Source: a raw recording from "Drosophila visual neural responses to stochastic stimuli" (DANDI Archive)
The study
The authors image neurons of the fly's motion-detection circuit during visual stimulation. They alter ion channel expression in single cell types to ask how the timing of excitatory and inhibitory inputs sets the speed tuning of motion detection. Mi1 is a medulla neuron that excites the direction-selective T4 cells.

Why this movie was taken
It is one of many recordings made to measure the responses of individual cell types, with and without manipulation. This is a control female fly with no manipulation listed (Mi1_GC6f). The optic lobe of the living fly is imaged by two-photon microscopy (930 nm); Mi1 neurons carry GCaMP6f, brighter when calcium rises. One grey-scale fluorescence panel. The session used visual stimuli, but what was shown during this clip, and when, is not stored. The clip is an excerpt (raw frames 220-999 of 6980), with 4 raw frames averaged per movie frame: 195 frames about 0.31 s apart, 0 to 59.69 s, assuming 13 Hz (the series header says 3 Hz, taken as an error). Smoothed by 1 px, fixed contrast, enlarged 2x; scale not recorded; possibly rotated or mirrored. Frames appear already motion-corrected, which can leave jumps or black margins; bleaching is uncorrected. Horizontal stripes or uniform flicker are probably stray stimulus light. Structures are not labelled.

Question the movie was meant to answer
Does the fluorescence of Mi1 neurons change over time during a visual-stimulus session in a control fly, and if so where and how fast?

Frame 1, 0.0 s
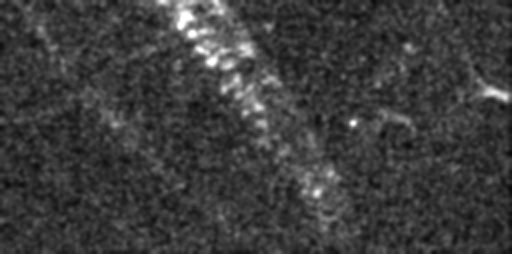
Mi1 neurons repeat once per column across the fly's medulla, so a sheet of them carries a map of visual space. In other work, Mi1 receives input mainly from the lamina neuron L1, depolarises when its patch of the scene brightens, and releases acetylcholine onto T4 dendrites in layer M10. T4 compares this excitation with differently timed inputs, including inhibition, from neighbouring columns to extract motion direction. Mi1 signals with graded voltage; depolarisation opens voltage-gated calcium channels, and GCaMP6f reports the resulting calcium rise, smoothed over some hundreds of milliseconds. This control fly shows how unmanipulated Mi1 behaves, the baseline against which altered channel expression can be judged.

Here Mi1 processes form an oblique band of bright puncta, probably the arbors or terminals of neighbouring columns within one medulla layer, perhaps M9/M10. A much fainter, roughly parallel band may be another layer of Mi1 arbors. Puncta at one end of the main band outshine those at the other, but a single frame cannot separate higher calcium from more GCaMP6f or better focus. Isolated bright processes beyond the band cannot be identified. Whether any column is responding awaits later frames.

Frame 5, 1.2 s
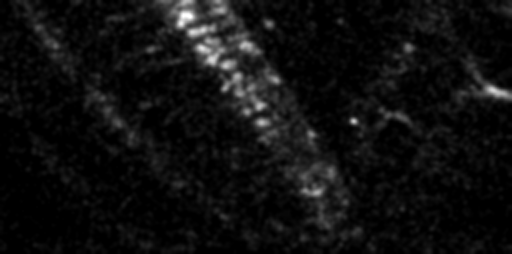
The Mi1 neurons show no clear calcium response yet, but their visual input may just have changed. Between about 0.6 and 1.2 s the background falls almost everywhere, including tissue without labelled processes. Calcium inside Mi1 cannot do that, so stray stimulus light probably dropped as the screen darkened. The Mi1 puncta keep their pattern, and their slight dimming at 1.2 s is about what losing this added light would produce. One punctum toward the dimmer end of the bright stretch gains signal by 0.6 s and stays visible, but a small focus shift could explain it.

If the screen did darken, Mi1, an ON cell in other work, should lose excitation and its calcium should fall over the next few hundred milliseconds, which this interval is too short to test. The darker background reveals faint fibres running from the main band toward the weaker one, probably Mi1 axons linking arbors in two medulla layers, perhaps M9/M10 and M5.

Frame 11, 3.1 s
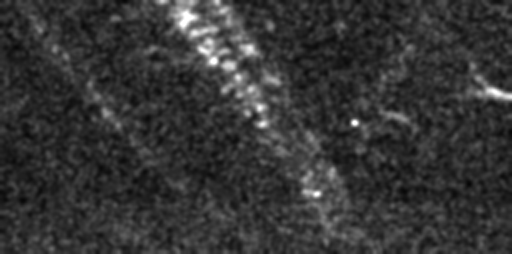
Mi1 calcium stays roughly steady through about 1.6 s of probable darkness. From 1.2 to 2.8 s the background remains low and the column puncta keep their pattern, flickering individually without a shared decline. The fall I suggested for a darkened screen is therefore not evident. Resting calcium may already be near its floor, so the baseline is mostly unstimulated GCaMP6f. Alternatively, these columns may view a part of the scene that did not change.

By 3.1 s the background jumps up within one frame, even in unlabelled tissue, so stray stimulus light has probably returned with a brighter screen. Some Mi1 puncta look slightly brighter, but added light could account for that. The brighter background also hides the thin fibres between layers, which need not have lost calcium. If these columns see the brightening, Mi1 calcium should rise over the next few hundred milliseconds. In other work, L1 hyperpolarises to light, which relieves Mi1 of glutamate-gated inhibition, with GABA receptors also contributing, and full-field flashes then give a calcium peak that relaxes to a plateau within 2 s (PMC6845231).

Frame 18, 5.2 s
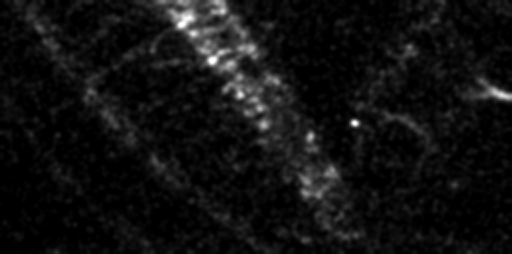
Mi1 columns show no shared calcium surge during nearly 2 s of probable screen light. The background stays high from 3.1 to 4.6 s, eases by 4.9 s and drops sharply at 5.2 s, yet the puncta keep their arrangement and mostly just flicker. If these columns had seen a strong brightening, relief from L1's inhibition should have raised calcium within this time. More probably, they viewed little local change, or opposing changes at different columns; stray light reports total screen output, not what each column sees.

One punctum between the bright stretch and the dimmer end is faint at first, becomes clearer by 3.7 s and remains distinct at 5.2 s without the added light. This could be a local calcium rise, but a small focus shift would look similar. With the darker background the fibres between the layers reappear, supporting masking rather than lost calcium, and a third, very faint band shows beyond the weaker one. Three roughly parallel bands of Mi1 arbors fit its known layers, probably M9/M10 for the brightest, then M5 and M1. Any Mi1 response to the new darkening is still too early to judge.

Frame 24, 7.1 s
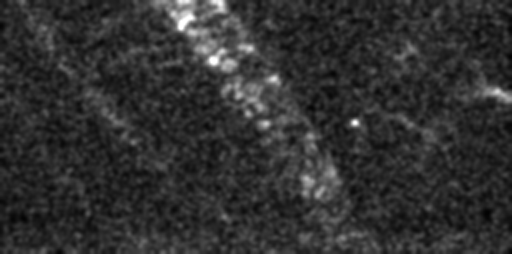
Mi1 calcium shows no clear shared change during this second probable dark period. From 5.2 to 6.8 s the column puncta keep their arrangement. Some in the middle of the main band look a little weaker late in the period. Renewed inhibition of Mi1 in the dark could let calcium drift down like this, but the change barely exceeds the flicker, and a small focus shift would look similar. The punctum I flagged as a possible local calcium rise does not follow the light: it is on average somewhat brighter through this darkness than in the light before it, dipping only at 6.5 s and again at 7.1 s as light returns. That points to slow focus drift or a slow local change, not an ON response.

The background jumps again at 7.1 s, so light and dark now appear to alternate about every 2 s. If every column saw full-field flashes, unmanipulated Mi1 should pulse with this rhythm. The lack of clear pulses makes local patterns, or columns viewing elsewhere, more likely. Any response to the new light would only be starting.

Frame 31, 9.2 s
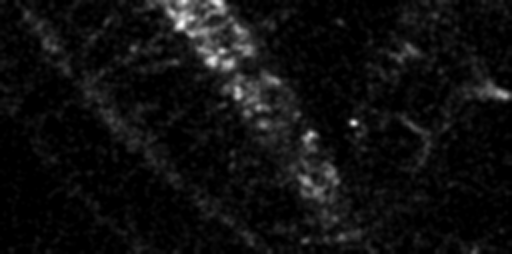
Mi1 columns again show no lasting calcium rise during this second probable light period. The bright stretch and the cluster at the dimmer end brighten together by roughly 10 to 15% at 8.6 to 8.9 s, then return to their earlier level by about 9.5 s. A relief from L1's inhibition at 7.1 s should act within a few hundred milliseconds, so a rise starting 1.5 s later and lasting about 0.6 s fits a full-field ON response poorly. A small movement through focus, or a brief feature crossing these columns, would explain it better.

The punctum I have been following is faint at 7.1 to 7.4 s, clearer by 7.7 s and distinct from 8.9 to 9.2 s. It also gained signal through the previous darkness, so its growth is not tied to the light and does not establish an L1-dependent response. Slow focus drift or a slow local calcium change could both produce it.

At 9.2 s the fainter layers and an outlying branched process stand out, mainly through unmasking as the added light drops.

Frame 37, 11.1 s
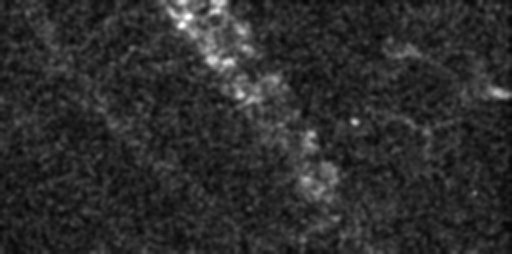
Mi1 arbors hold a steady calcium signal through this third probable dark period. From 9.2 to 10.8 s, the punctum I have been following stays distinct, as do the cluster at the dimmer end and the pair at the lower edge of the bright stretch. A few mid-band puncta perhaps weaken, but they fluctuate too much to establish a fall. Loss of light should restore inhibition onto an ON cell, so the lack of a shared fall suggests that much of this signal is resting GCaMP6f fluorescence.

The background jumps again at 11.1 s, so probable light onsets at about 3.1, 7.1 and 11.1 s fit a regular 4 s cycle. The followed punctum softens at this onset, and the isolated spot loses nearly a third of its signal. Added light cannot itself dim either, so reduced contrast or a small movement is likelier than a sudden calcium loss.

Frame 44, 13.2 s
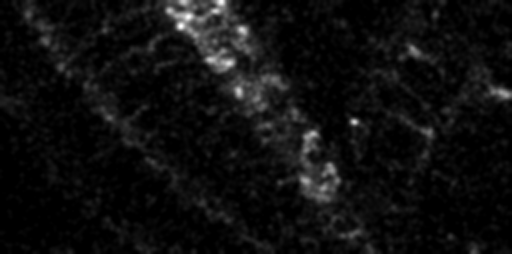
Mi1 columns show no convincing shared calcium rise in this third probable light period, which ends between 12.9 and 13.2 s, keeping the 4 s cycle. The followed punctum is soft until 11.7 s, brighter at 12.3 s, weaker at 12.6 s and brighter again at 12.9 s. A mid-band punctum also weakens at 12.6 s, while the isolated spot does the reverse, dimmer at 12.3 and 12.9 s but brighter at 12.6 s. Opposite swings within about 0.3 s suggest that the brain shifts slightly through the focal plane, perhaps with breathing or muscle movement, though separate activity or noise cannot be excluded.

At 13.2 s the main arbors remain distinct without the added light, consistent with a resting GCaMP6f baseline. The interlayer fibres and fainter layer reappear through unmasking, so their visibility does not report a new calcium rise.

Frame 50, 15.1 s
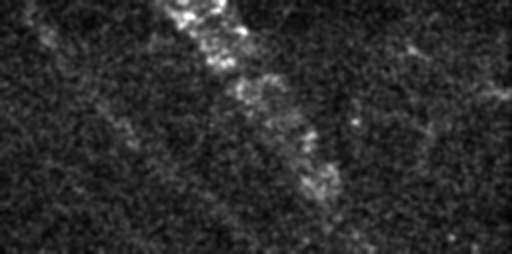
Mi1 calcium again shows no shared fall through another full probable dark phase, from 13.2 to 14.8 s. One mid-band punctum weakens stepwise after 13.2 s, as returning inhibition in the dark would predict, but the neighbouring arc of processes does not fall with it and is, if anything, clearer from 14.2 s. That argues against a common loss of drive.

Small focus shifts more easily explain most of this. The punctum I have been following alternates between elongated and compact or split shapes, different stretches of the interlayer fibres come into view, and the isolated spot dims to about half by 14.5 s and then partly recovers. Calcium alone would brighten or dim an arbor without exposing different parts of it.

Several arbors loop around darker centres, probably Mi1 branches surrounding unlabelled neurites of their column. At 15.1 s stray light returns, keeping the 4 s cycle; the brighter puncta at this onset could simply carry added light, since a calcium response would have barely begun.

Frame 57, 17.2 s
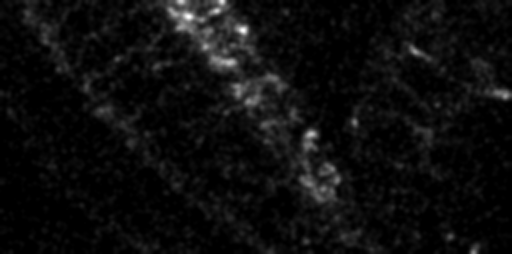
Mi1 columns again show no shared calcium rise during this fourth probable light period, which ends between 16.9 and 17.2 s and keeps the 4 s cycle. One arbor does repeat its earlier behaviour: the followed punctum softens by about a quarter at 15.4 s, just after light onset, recovers by 15.7 to 16.0 s, is brightest at its upper end at 16.9 s and remains distinct at 17.2 s without the added light. It also softened around the onsets at 7.1 and 11.1 s, so a link to the stimulus now deserves more weight than random drift alone, although it dipped as deeply at 13.5 s with no onset.

The link need not be a calcium response. Brightening should relieve Mi1 of inhibition and raise its calcium, not lower it, and neighbouring arbors do not change with this one. The fly may instead move slightly when the screen brightens, since the isolated spot also weakens at 15.4 s. A small local response remains possible. The loops and interlayer fibres at 17.2 s are mainly unmasked resting GCaMP6f.

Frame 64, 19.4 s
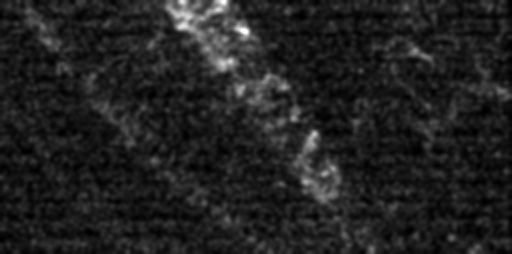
Mi1 calcium holds near its resting level through another full probable dark phase, again without the shared decline expected if inhibition had returned. From 17.2 to 18.8 s the bright stretch, mid-band loops and dimmer-end cluster all persist with only uneven flicker. Several interlayer fibres, probably Mi1 axons, are clearest at 17.8 to 18.5 s and thin out by 18.8 s, as expected if the focal plane drifts across them. Slow drift is also the likeliest reason the bright stretch is now roughly a sixth dimmer than in the first 5 s while one punctum on its outer edge has about doubled; bleaching could add to the loss but not to the gain.

Stray light returns at 19.1 s, on the 4 s rhythm, but at under half its earlier strength and broken into fine stripes, so the stimulus itself has changed. The screen has probably gone to an intermediate grey, or to a pattern with constant total light, and the stripes are probably the display's refresh. The followed punctum does not soften this time; by 19.4 s it has become a straighter, oblique process, while the isolated spot and a process beyond the band fade. Any slower Mi1 response remains untested.

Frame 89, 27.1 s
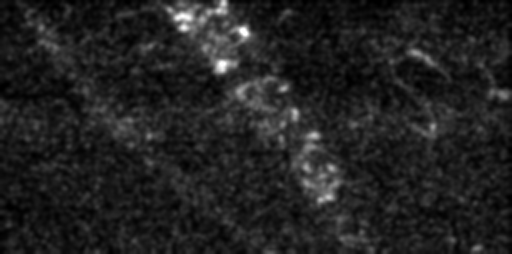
Mi1 columns still show no shared calcium rise or fall, although their visual input has probably changed. Fine stray-light stripes hold a steady average from 19.1 to about 24 s, when the 4 s cycle would have brought darkness. At the assumed scan rate the stripes are far too fast for Mi1 calcium to follow, so they probably come from display refresh while the screen showed a steady grey or a pattern of constant total light. From 24.3 s they give way to broad bands whose brightness differs from frame to frame, as irregular flicker of the whole screen would produce. Mi1 should prefer such brightness changes to a steady grey, yet the columns' average level is the same in both.

The mid-band arbors form two small adjoining loops at 21.8 s, a thin oblique loop at 23.4 s, scattered puncta at 25.8 s and a wider loop at 27.1 s. The followed process, upright until 25.8 s, becomes a short cap, while the cluster below it fills with puncta and more of the outlying curved fibre appears. Calcium would brighten or dim fixed branches; exposing different ones points to small movements through the focal plane. One punctum at the lower edge of the bright stretch is stronger at 27.1 s, but focus could explain that too.

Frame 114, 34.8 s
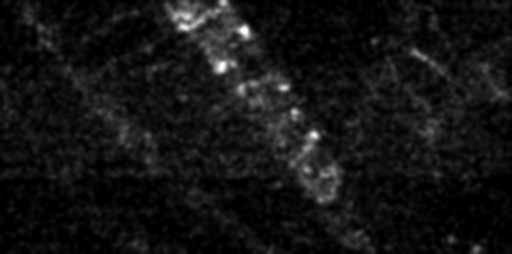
Mi1 columns still hold a near-resting calcium level, with no shared rise or fall even though the stimulus alternates again. Broad, changing stray light lasts to 28.9 s, fine stripes with a steady average run from 29.2 to 33.8 s, and from 34.2 s the brightness varies again, almost vanishing at 34.8 s. Each regime so far lasts about 5 s, so the session probably alternates a steady grey, or constant-light pattern, with irregular flicker. The columns average about the same in both. Fast brightening and darkening could drive Mi1 both ways and leave average GCaMP6f little changed, or these columns may not view the screen.

The mid-band arbors show paired loops at 28.3 s and again, less cleanly, at 32.3 s, like those at 21.8 s. This return suggests small back-and-forth movements across a fixed arbor rather than remodelling. The followed process likewise lengthens from a cap into an oblique branch.

At 34.8 s its tip and a mid-band punctum stand out despite less added light. Local calcium may have risen there, but the neighbouring loop fades, so focus remains as likely.

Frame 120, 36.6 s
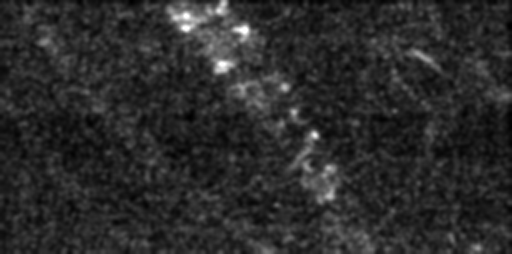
Mi1 calcium stays near its resting level, with no rise or fall shared across the columns, although their visual input is probably changing several times a second. Bands of weaker stray light lie across different scan lines in successive frames, so screen brightness probably varies during each scan. GCaMP6f would blur L1-driven responses that fast, so a flat signal does not prove Mi1 is silent.

The followed process is oblique at 34.8 s, beaded by 35.4 s, curved into the cluster's loop at 35.7 s, oblique again at 36.0 s, short at 36.3 s and a long thin branch at 36.6 s. Reversals within 0.3 s are too fast for remodelling and expose different branches, so small brain movements are likelier than calcium changes. The loop that faded at 34.8 s is back by 35.1 s, also favouring focus. The process's tip stays bright throughout, which weakens the brief local calcium rise I suggested and fits a steady baseline. The fainter layer is mostly masked by added light at 36.6 s.

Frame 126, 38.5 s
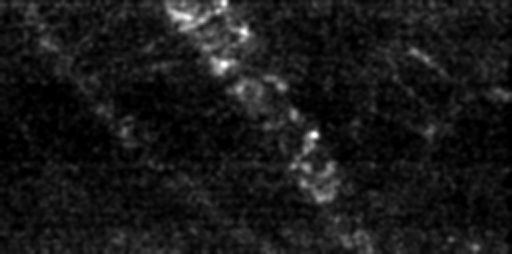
One Mi1 arbor gains signal while the columns as a whole stay near resting calcium. The tip of the followed process brightens by about 40% between 36.6 and 38.5 s, most of it by 37.2 s, and joins the cluster's loop. The bright stretch does not rise with it, and the gain survives when the added light drops at 38.5 s, so unmasking or stray light cannot explain it. A local calcium rise is possible if this column saw a brightening its neighbours did not; a small movement bringing a thicker part of the branch into focus is at least as likely.

The screen probably keeps flickering irregularly, because stray-light bands still shift between scan lines throughout, and an Mi1 response to the drop at 38.5 s could not yet show.

The mid-band branches form a broad arch at 36.9 s, break up by 37.8 s, then close into a small ring at 38.2 s that persists at 38.5 s. Regrowth within a second is implausible, so small movements probably expose different branches of steadily labelled arbors; flicker and noise may contribute. Puncta in the fainter layer stand out at 38.5 s where the background is lowest, so unmasking explains them better than a calcium rise.

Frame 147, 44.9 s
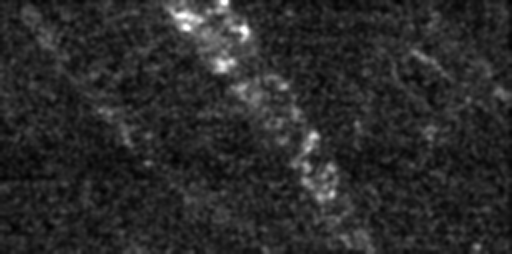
One Mi1 arbor brightens and fades over several seconds while the other columns stay near resting calcium. The tip of the followed process climbs by about a third to a peak at 40.9 s, stays high to 42.2 s, drops by about a quarter at 42.5 s and is lowest at 44.9 s; its shaft follows less strongly. The bright stretch shows no matching rise and fall. A local calcium rise and decay could have this shape, but so could a branch moving slowly in and out of focus.

The stimulus probably returns to a steady grey or constant-light pattern from 39.4 to 44.0 s, when fine stripes appear, and to irregular flicker from 44.3 s. The tip starts rising before the first switch and falls before the second, so it does not simply follow them.

The mid-band ring opens into a beaded arch at 39.4 s, is a clear ring again by 40.9 s, stays recognisable to 44.3 s, then breaks up at 44.9 s. The same form returning suggests fixed branches moving through focus, and its loss just as the tip reaches its minimum makes a focus shift the likelier cause of that last dimming.

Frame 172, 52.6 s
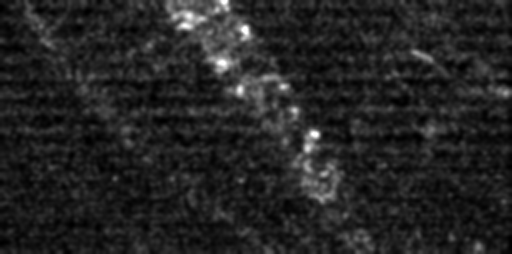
Mi1 columns remain near resting calcium, with no rise or fall shared along the band, although the stimulus switches again. Stray light varies from frame to frame until 48.9 s, as irregular screen flicker would, then shows fine stripes with a steady average from 49.2 s through 52.6 s, probably a grey screen or constant-light pattern. The bright stretch barely differs between them. Either these columns see little change, or their excitation and inhibition alternate too fast to alter average GCaMP6f.

The followed process is the exception. Its tip regains its brightness by 46.2 s, weakens by about a fifth at 48.9 s, rises by about half to a peak at 50.8 to 51.1 s, then falls back by about a fifth by 52.6 s. Repeated waxing and waning over seconds in one arbor could be local calcium changes, and the late peak comes under the steady screen, so total screen light is not its simple cause.

The mid-band ring is often present with the bright tip, but it breaks into oblique fragments at 50.2 s and a beaded arch at 51.4 s while the tip stays bright. Small tilts or sideways movements could expose different mid-band branches this way, so focus cannot be separated from calcium here either.

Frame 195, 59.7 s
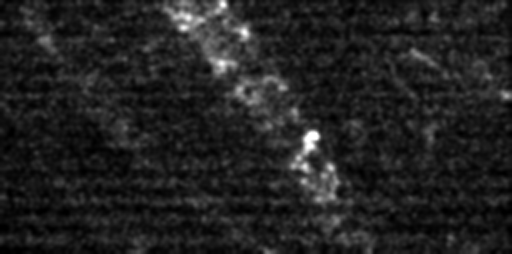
One Mi1 arbor strengthens while the other columns end the minute near resting calcium. The tip of the followed process climbs by about four fifths between 53.5 and 57.5 s and its shaft by about half between 56.0 and 57.5 s; both then stay high to 59.7 s, whether or not added light is present. Unmasking cannot explain this, and the bright stretch does not strengthen with it. A local calcium rise lasting seconds is possible, but so is better focus on a thick part of the branch.

This arbor has gained signal in steps through the whole minute, to about four times its starting level, across light, dark and every later stimulus. So slow a trend fits depth drift better than a visual response, although shorter calcium changes could ride on it. The screen probably flickers irregularly from about 54.5 to 58.8 s, then returns to a steady state at 59.1 s. The mid-band loop is blurred at 56.0 s and re-formed by 59.7 s, which again fits fixed branches moving through focus.

Over the clip, changing screen light evokes no reliable shared response in this control fly. That does not show Mi1 is unresponsive: without the stimulus record, local or fast responses cannot be separated from movement.

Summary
Mi1 neurons repeat once per medulla column. In other work, light hyperpolarises L1, relieving Mi1 of glutamate-gated and GABA-mediated inhibition; Mi1 calcium rises at light onset (PMC6845231), and Mi1 excites T4 dendrites with acetylcholine (PMC8891015). GCaMP6f reports the calcium step, smoothed over hundreds of milliseconds.

Here Mi1 arbors form a bright band, a fainter one and a very faint third, probably M9/M10, M5 and M1, with probable axons between them. Stray light suggests that the screen switched between dark and bright every 2 s until 19.1 s. It then went to an intermediate level, alternating about every 5 s between steady light and irregular flicker. Through all of this most columns stayed near a steady, probably resting, signal. The bright stretch lost roughly a sixth of its signal in the first 20 s and then held, while dense puncta gave way to open loops, probably through slow drift in depth. One process between the main stretch and the dimmer cluster instead gained about fourfold over the minute, with further peaks near 41, 51 and 57 to 60 s.

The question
The movie answers this only partly. Fluorescence changes, but no shared rise follows the four bright onsets at 3.1, 7.1, 11.1 and 15.1 s: averaged over these cycles, the main band's contrast differs between light and dark by less than about 3%. Nor does the bright stretch's mean differ clearly between steady light and flicker later. Whole-field jumps, as at 3.1 and 5.2 s, include unlabelled tissue and are probably stray light. Shape changes within about 0.3 s (35.4 to 36.6 s) are too fast for remodelling and mostly explained by movement. The best candidate for calcium changes is the single process, which rises and falls over seconds, though focus could explain it. Without the stimulus record, Mi1 cannot be called unresponsive; local, fast or averaged-out responses remain possible.

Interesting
1. The brain may move when light returns. The followed process softened at or just after the onsets at 7.1, 11.1 and 15.1 s, and the isolated spot faded sharply at 11.1 s. The fly may react to brightening. Confidence is low to moderate: there are few onsets, the process dipped as deeply at 13.5 s without one, and added light reduces contrast. Filming the fly's body and co-expressing a calcium-insensitive red marker would test it.

2. One process waxed and waned over seconds (37 to 45 s, 49 to 53 s, 53 to 60 s) while the bright stretch did not. Its column might have seen local contrast, or its calcium might be regulated separately. Confidence is low, because its signal also climbs slowly through every stimulus, as depth drift would produce. Red-marker ratios and receptive-field mapping of that column would separate calcium from focus.

3. Arbors loop around darker centres (17.2 s, 40.9 s, 59.7 s). Mi1 branches may wrap unlabelled neurites of their column, placing synapses around a shared core. The loops themselves are clear; what fills them is a guess. A z-stack with a second label for T4 or other columnar neurons, compared with the connectome, would show it.

